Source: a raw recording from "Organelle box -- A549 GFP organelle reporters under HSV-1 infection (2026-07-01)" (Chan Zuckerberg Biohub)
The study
Live human lung adenocarcinoma cells (A549), each well carrying one GFP-tagged organelle marker, were left uninfected or given mCherry-tagged herpes simplex virus 1 at MOI 3. The collection records organelle reporters, label-free phase, DNA and virus signal over time. For this marker there are 9 uninfected fields (well A6) and 16 infected fields (well B6).

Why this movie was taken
It is one uninfected control field from well A6, for comparison with infected fields. Top left: GFP-tagged CLTA, a marker for clathrin-coated vesicles, as a maximum projection that may not span the whole cell depth. Top right: phase reconstructed from brightfield, one plane. Bottom left: the virus's mCherry channel, one plane; no virus was added here. Bottom right: Hoechst (DNA), one plane. Spinning-disk confocal, 0.351 µm per pixel. Seven frames at 0, 3, 6, 9, 12, 15 and 18 h, timed from virus addition to the infected wells. Cells can move, divide or detach unseen between frames. Fluorescence is reduced in size, shown at gamma 0.7 with fixed contrast, and can saturate; bleaching, drift and focus are uncorrected. Fields of one well may overlap and are not independent replicates. The recording was not chosen for its content and may be uneventful.

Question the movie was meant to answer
Without virus, what do the CLTA signal, cell shape and number, nuclei and mCherry channel look like over 18 h, and does any of them change?

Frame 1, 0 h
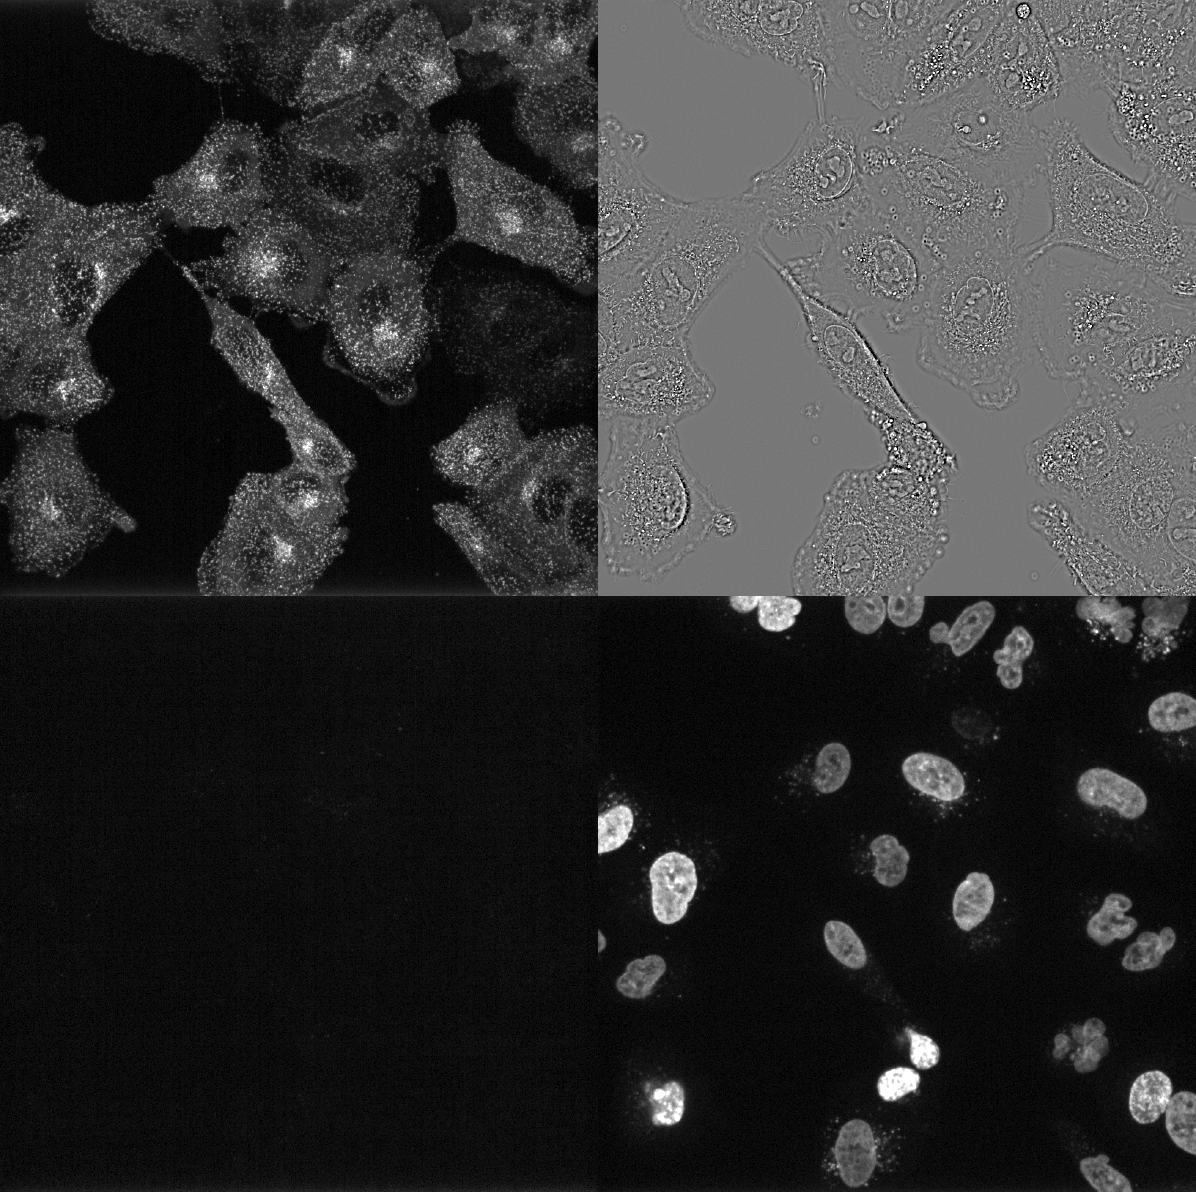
These A549 cells are running steady clathrin traffic. Clathrin light chain A (CLTA) is part of the coat that, in other work, bends membrane into vesicles at the plasma membrane during endocytosis and at the trans-Golgi network and endosomes during sorting. Both pools seem to be present: CLTA puncta stud each cell out to its edges, probably coated pits and vesicles, and a dense cluster sits beside many nuclei, probably Golgi and recycling endosomes. The projection stacks the cell surfaces over the interior, and single coats form and vanish within minutes, so 3 h sampling can follow only their overall distribution. CLTA level differs between cells, with a faint patch at the right-hand side of the island.

The cells are spread and attached in subconfluent islands with open space to move into; one is stretched into a spindle. No clear mitotic figure is visible. Nuclei are already heterogeneous: many are smooth ovals, but several are lobed or split into clustered lobes, and a few are small and bright, suggesting earlier faulty divisions, stress or compaction. Hoechst specks around some nuclei may be dye in lysosomes or mitochondrial DNA. The mCherry channel is essentially empty, as expected without virus. The experiment asks whether this baseline drifts by itself, since odd nuclei here cannot be blamed on HSV-1.

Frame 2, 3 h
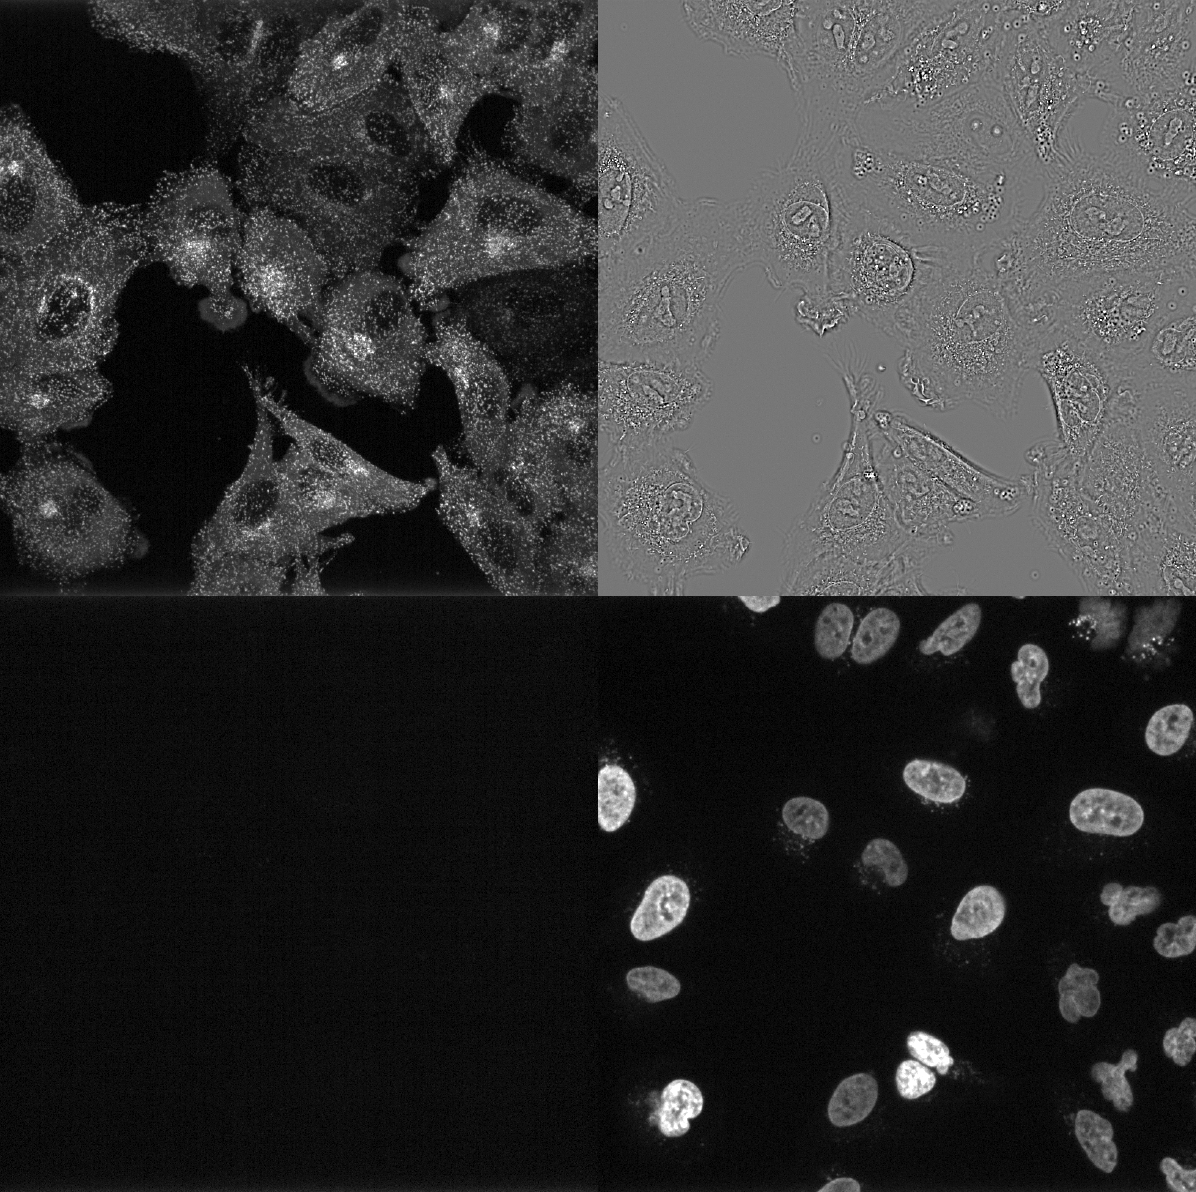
The cells are migrating and reshaping while clathrin traffic keeps its general layout: CLTA puncta still stud the cell bodies and dense clusters remain beside many nuclei. The spindle cell has probably released its upper attachment and contracted toward its lower neighbours. Its oval nucleus seems to have moved with it, and thin processes at the tapered end look like retraction fibres, membrane still held at old adhesions. Elsewhere, a cell on the lower right has elongated into open space, and contacts at the upper right have parted.

The paired compact, Hoechst-bright nuclei now sit in a flatter, well-spread area with two CLTA clusters. That argues against dying cells; they could be daughters of a recent division, though none was seen. The lobed nuclei persist while their lobes shift, so those cells are motile and viable. One nucleus is indented facing its CLTA cluster, possibly by the centrosome and Golgi. No mitotic figure is clear, and mCherry remains empty.

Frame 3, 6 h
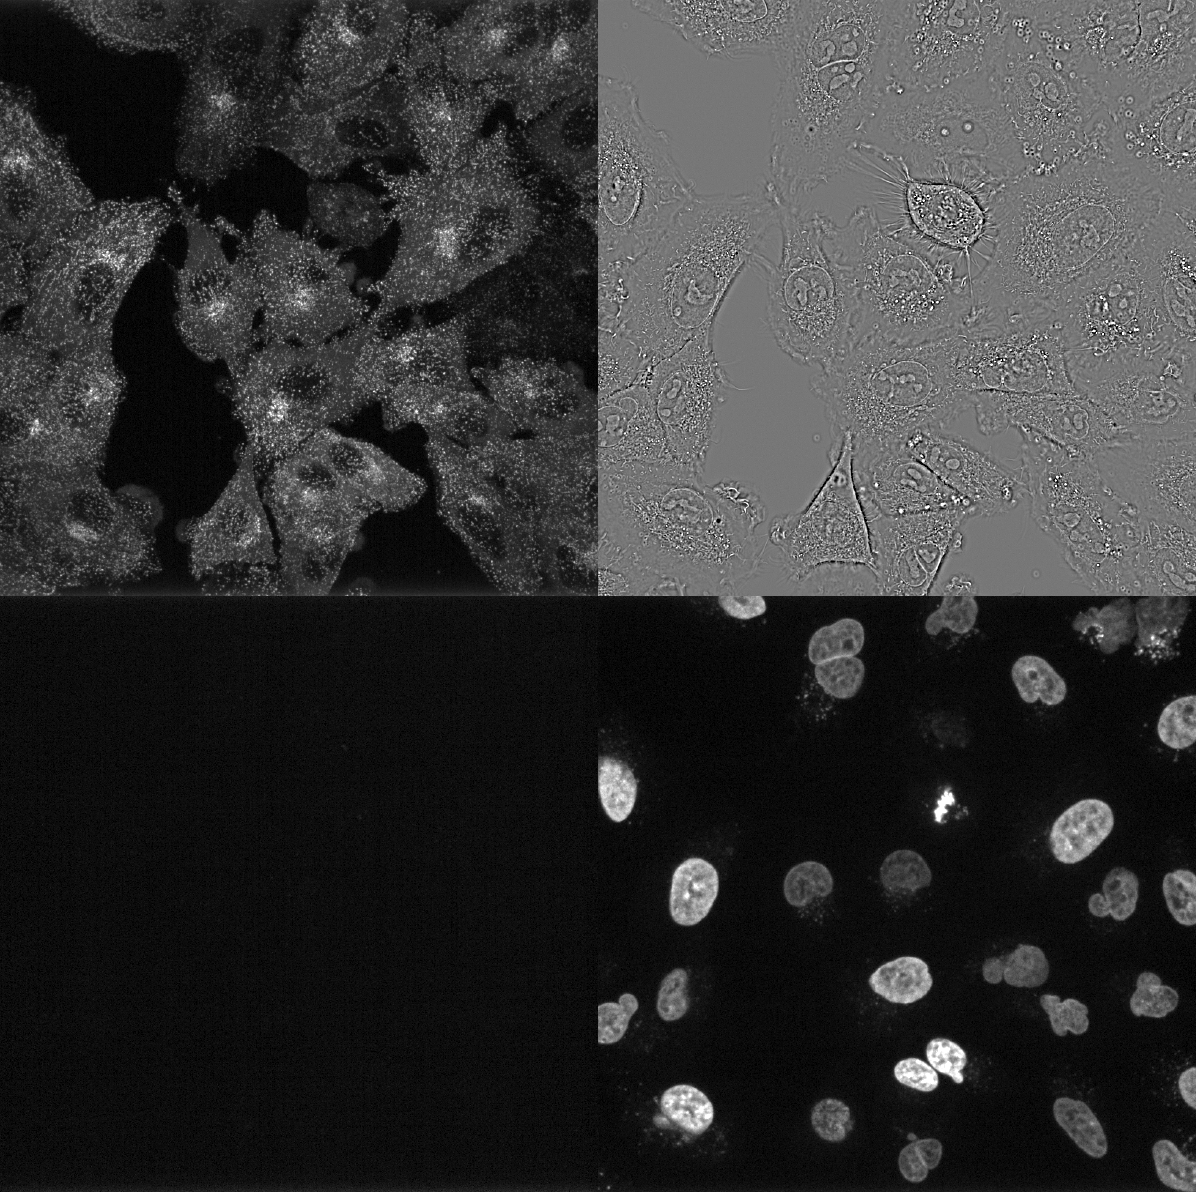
One cell has entered mitosis, the first clear division figure in this control. The cell near the centre, which had a smooth oval nucleus and a flat body at 3 h, has rounded up on radiating retraction fibres, and its DNA is now a small, intensely Hoechst-bright irregular bar with specks beside it. This fits prometaphase or an imperfectly aligned metaphase; apoptotic condensation is less likely, since the outline is intact and unblebbed. Its CLTA is no dimmer than it was at 3 h, and its cluster was weak then too, so the Golgi dispersal known in mitosis cannot be read from this low-CLTA cell.

The former spindle cell is now a broad, sharp-edged triangle with an extended tip. Its nucleus has shrunk by about a third, with mottled chromatin and no nucleolus or envelope visible in phase; it may be entering prophase, or may only lie out of focus in a thicker cell. Interphase cells keep migrating. The compact cell below the mitotic one has flattened, so its earlier rounding was reversible. Paired nuclei near the top have rotated and pressed together beside one CLTA cluster, suggesting a binucleate cell. Peripheral puncta and juxtanuclear clusters persist elsewhere, lobed nuclei remain, and mCherry stays essentially empty.

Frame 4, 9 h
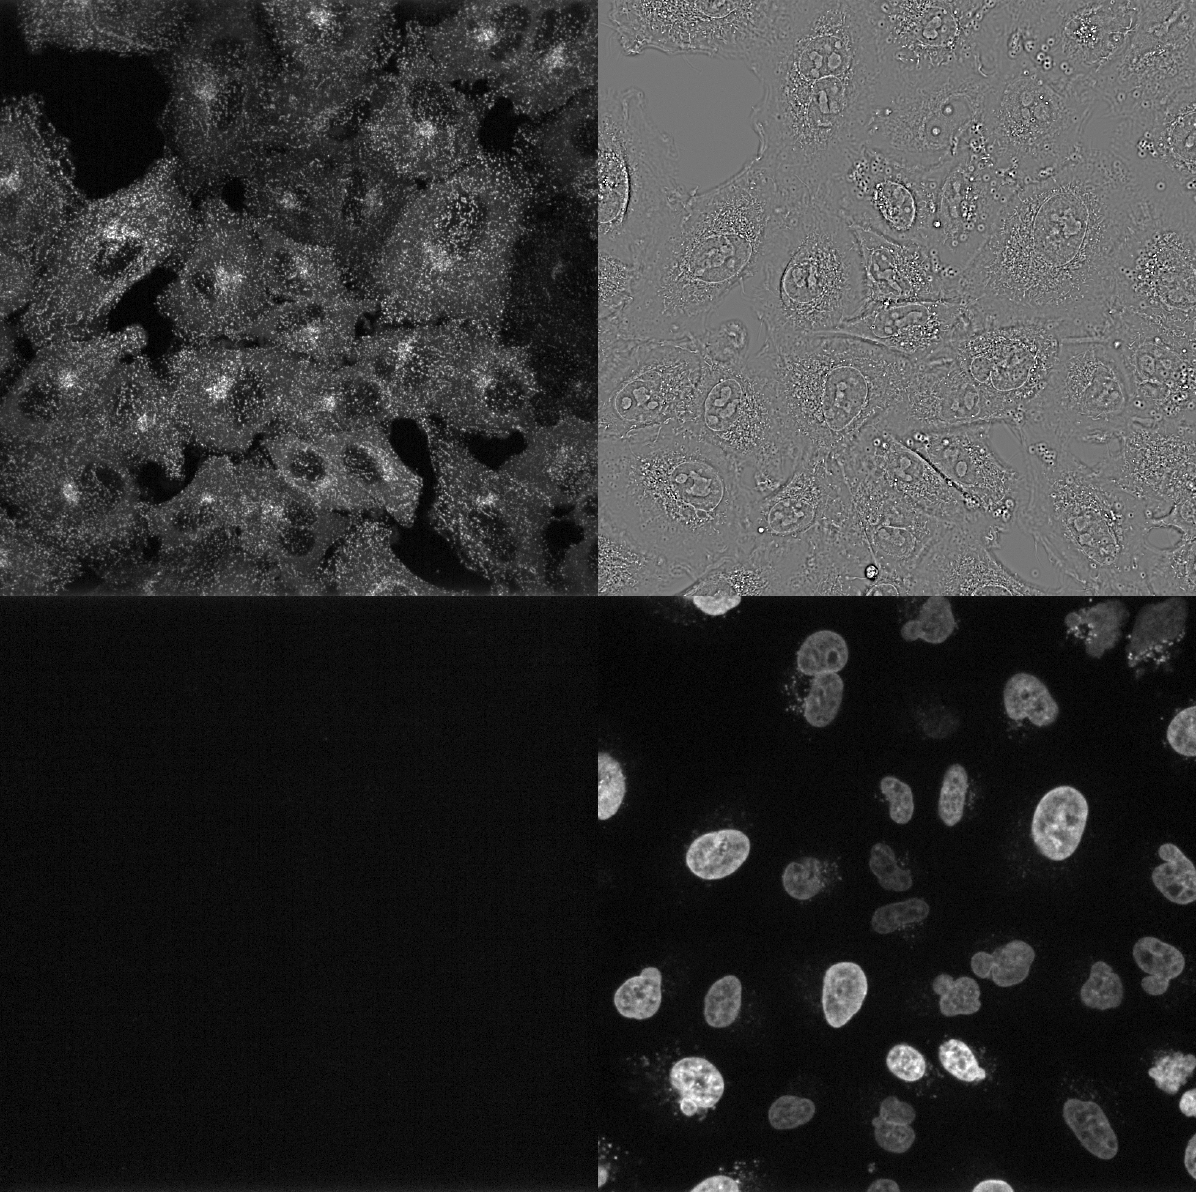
At least two cells completed division in these 3 h, so the control population is proliferating. The mitotic cell from 6 h has been replaced by two small, elongated nuclei with decondensed chromatin in flat, spread cells. The retraction fibres are gone, so the cell exited mitosis and respread, and its chromosomes were not fatally misaligned. Just below, one dim, round nucleus has become two similarly dim, elongated ones in separate cells. This second division probably fell entirely between frames. Its daughters each carry a compact juxtanuclear CLTA cluster, and the first pair's dim CLTA now gathers into clusters brighter than any patch in the rounded mother, consistent with Golgi and endosome reassembly.

The triangular cell has flattened and lost its tip. Its nucleus has nucleoli and a clear outline again but stays small, as a daughter's would; no sister can be assigned, so its division is only possible.

Neighbouring cells have spread and migrated into the gaps, joining the islands, and cells now cover about 90% of the field. The bright paired nuclei have moved apart across a clear cell boundary, supporting separate cells, while the upper pair still shares a cluster, as a binucleate cell would. Lobed nuclei persist and mCherry remains empty.

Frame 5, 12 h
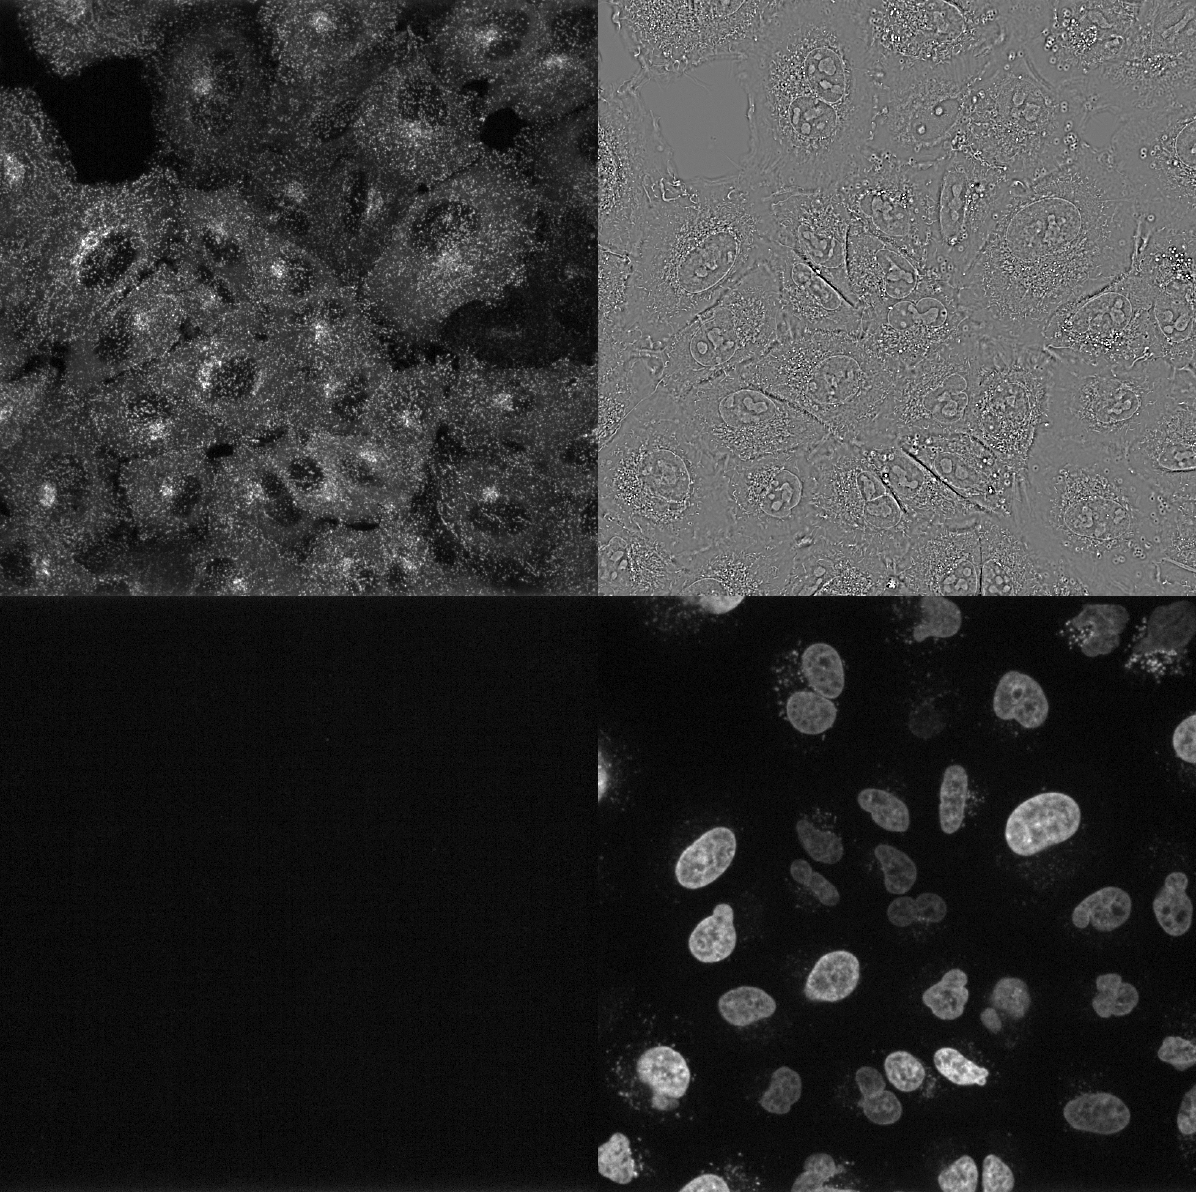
The population keeps proliferating, with a third division completed near the centre. The dim, round nucleus left of the earlier daughters has become two small, similarly dim nuclei in flat cells with a sharp boundary between them. Mitosis itself fell between frames. At the lower border, where one nucleus was partly in view, two mirror-image nuclei now face each other across a straight cell boundary, each with its own CLTA cluster. They are probably sisters too, although the border hides part of their history.

One of the central new nuclei is constricted into two lobes, and a daughter nucleus from the previous division has changed from a smooth rod to a dumbbell. Nuclear lobing can therefore appear within hours of division and without virus, probably through uneven envelope reassembly or cytoskeletal squeezing; faulty chromosome segregation remains possible. In an older lobed nucleus to their lower right, the small lobe now looks detached, although a thin bridge could lie outside the plane.

Migration and spreading have closed most gaps, including one now occupied by a cell that carried its lobed nucleus along; the upper-left gap has narrowed. CLTA puncta and juxtanuclear clusters persist through this crowding, and mCherry remains empty.

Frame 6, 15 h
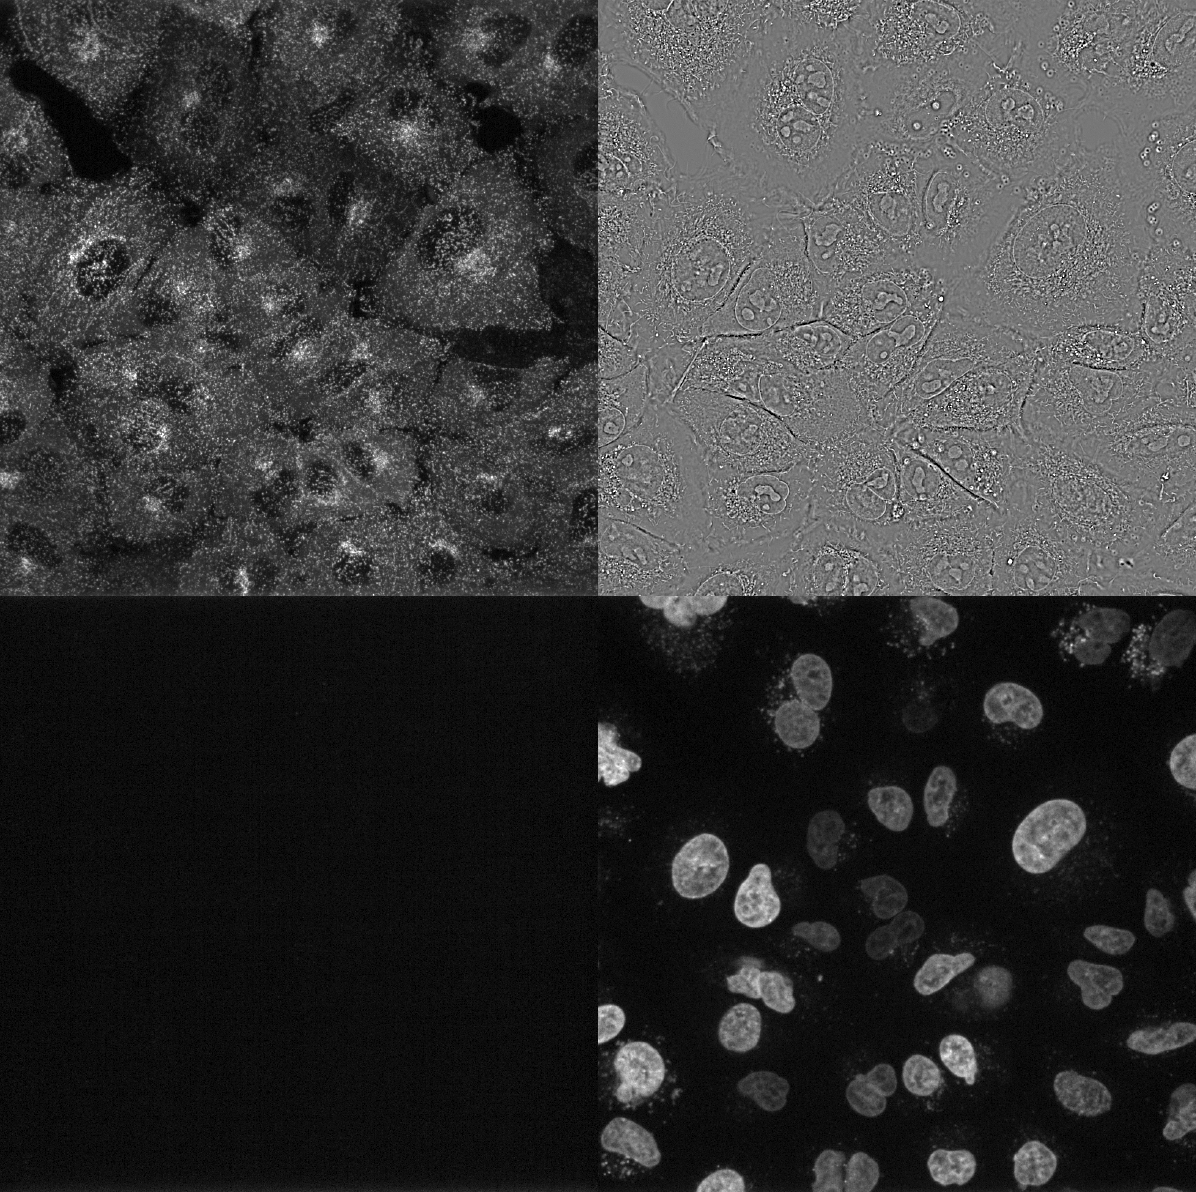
Two more divisions have probably occurred. Below and to the left of the centre, the large, smooth, bright oval nucleus is gone, and nearby lie two touching nuclei, one elongated and one folded, with equal Hoechst brightness and together about as much signal as the missing one. Mitosis between frames with uneven re-formation of the envelopes would explain this, although a binucleate cell remains possible. At right, one of the very low-CLTA cells, which had a large nucleus with a side lobe, has been replaced by two smooth nuclei about half its area, both in low-CLTA cytoplasm with sharp new edges. If they are sisters, as is likely, mitosis has erased the mother's lobe.

No condensed mitotic figure is visible, but an oval nucleus at lower right has shrunk and coarsened, and its outline is lost in phase, as in prophase or a slight change of focus. The central dumbbells show that nuclear shape is partly reversible: one has become a tapered oval, favouring mechanical squeezing there, while the other keeps its waist.

Crowding also reshapes cells. The large cell at right has become angular and squeezes one low-CLTA cell into a narrow band, and the upper-left gap is a slit. CLTA puncta and juxtanuclear clusters persist, and mCherry remains empty.

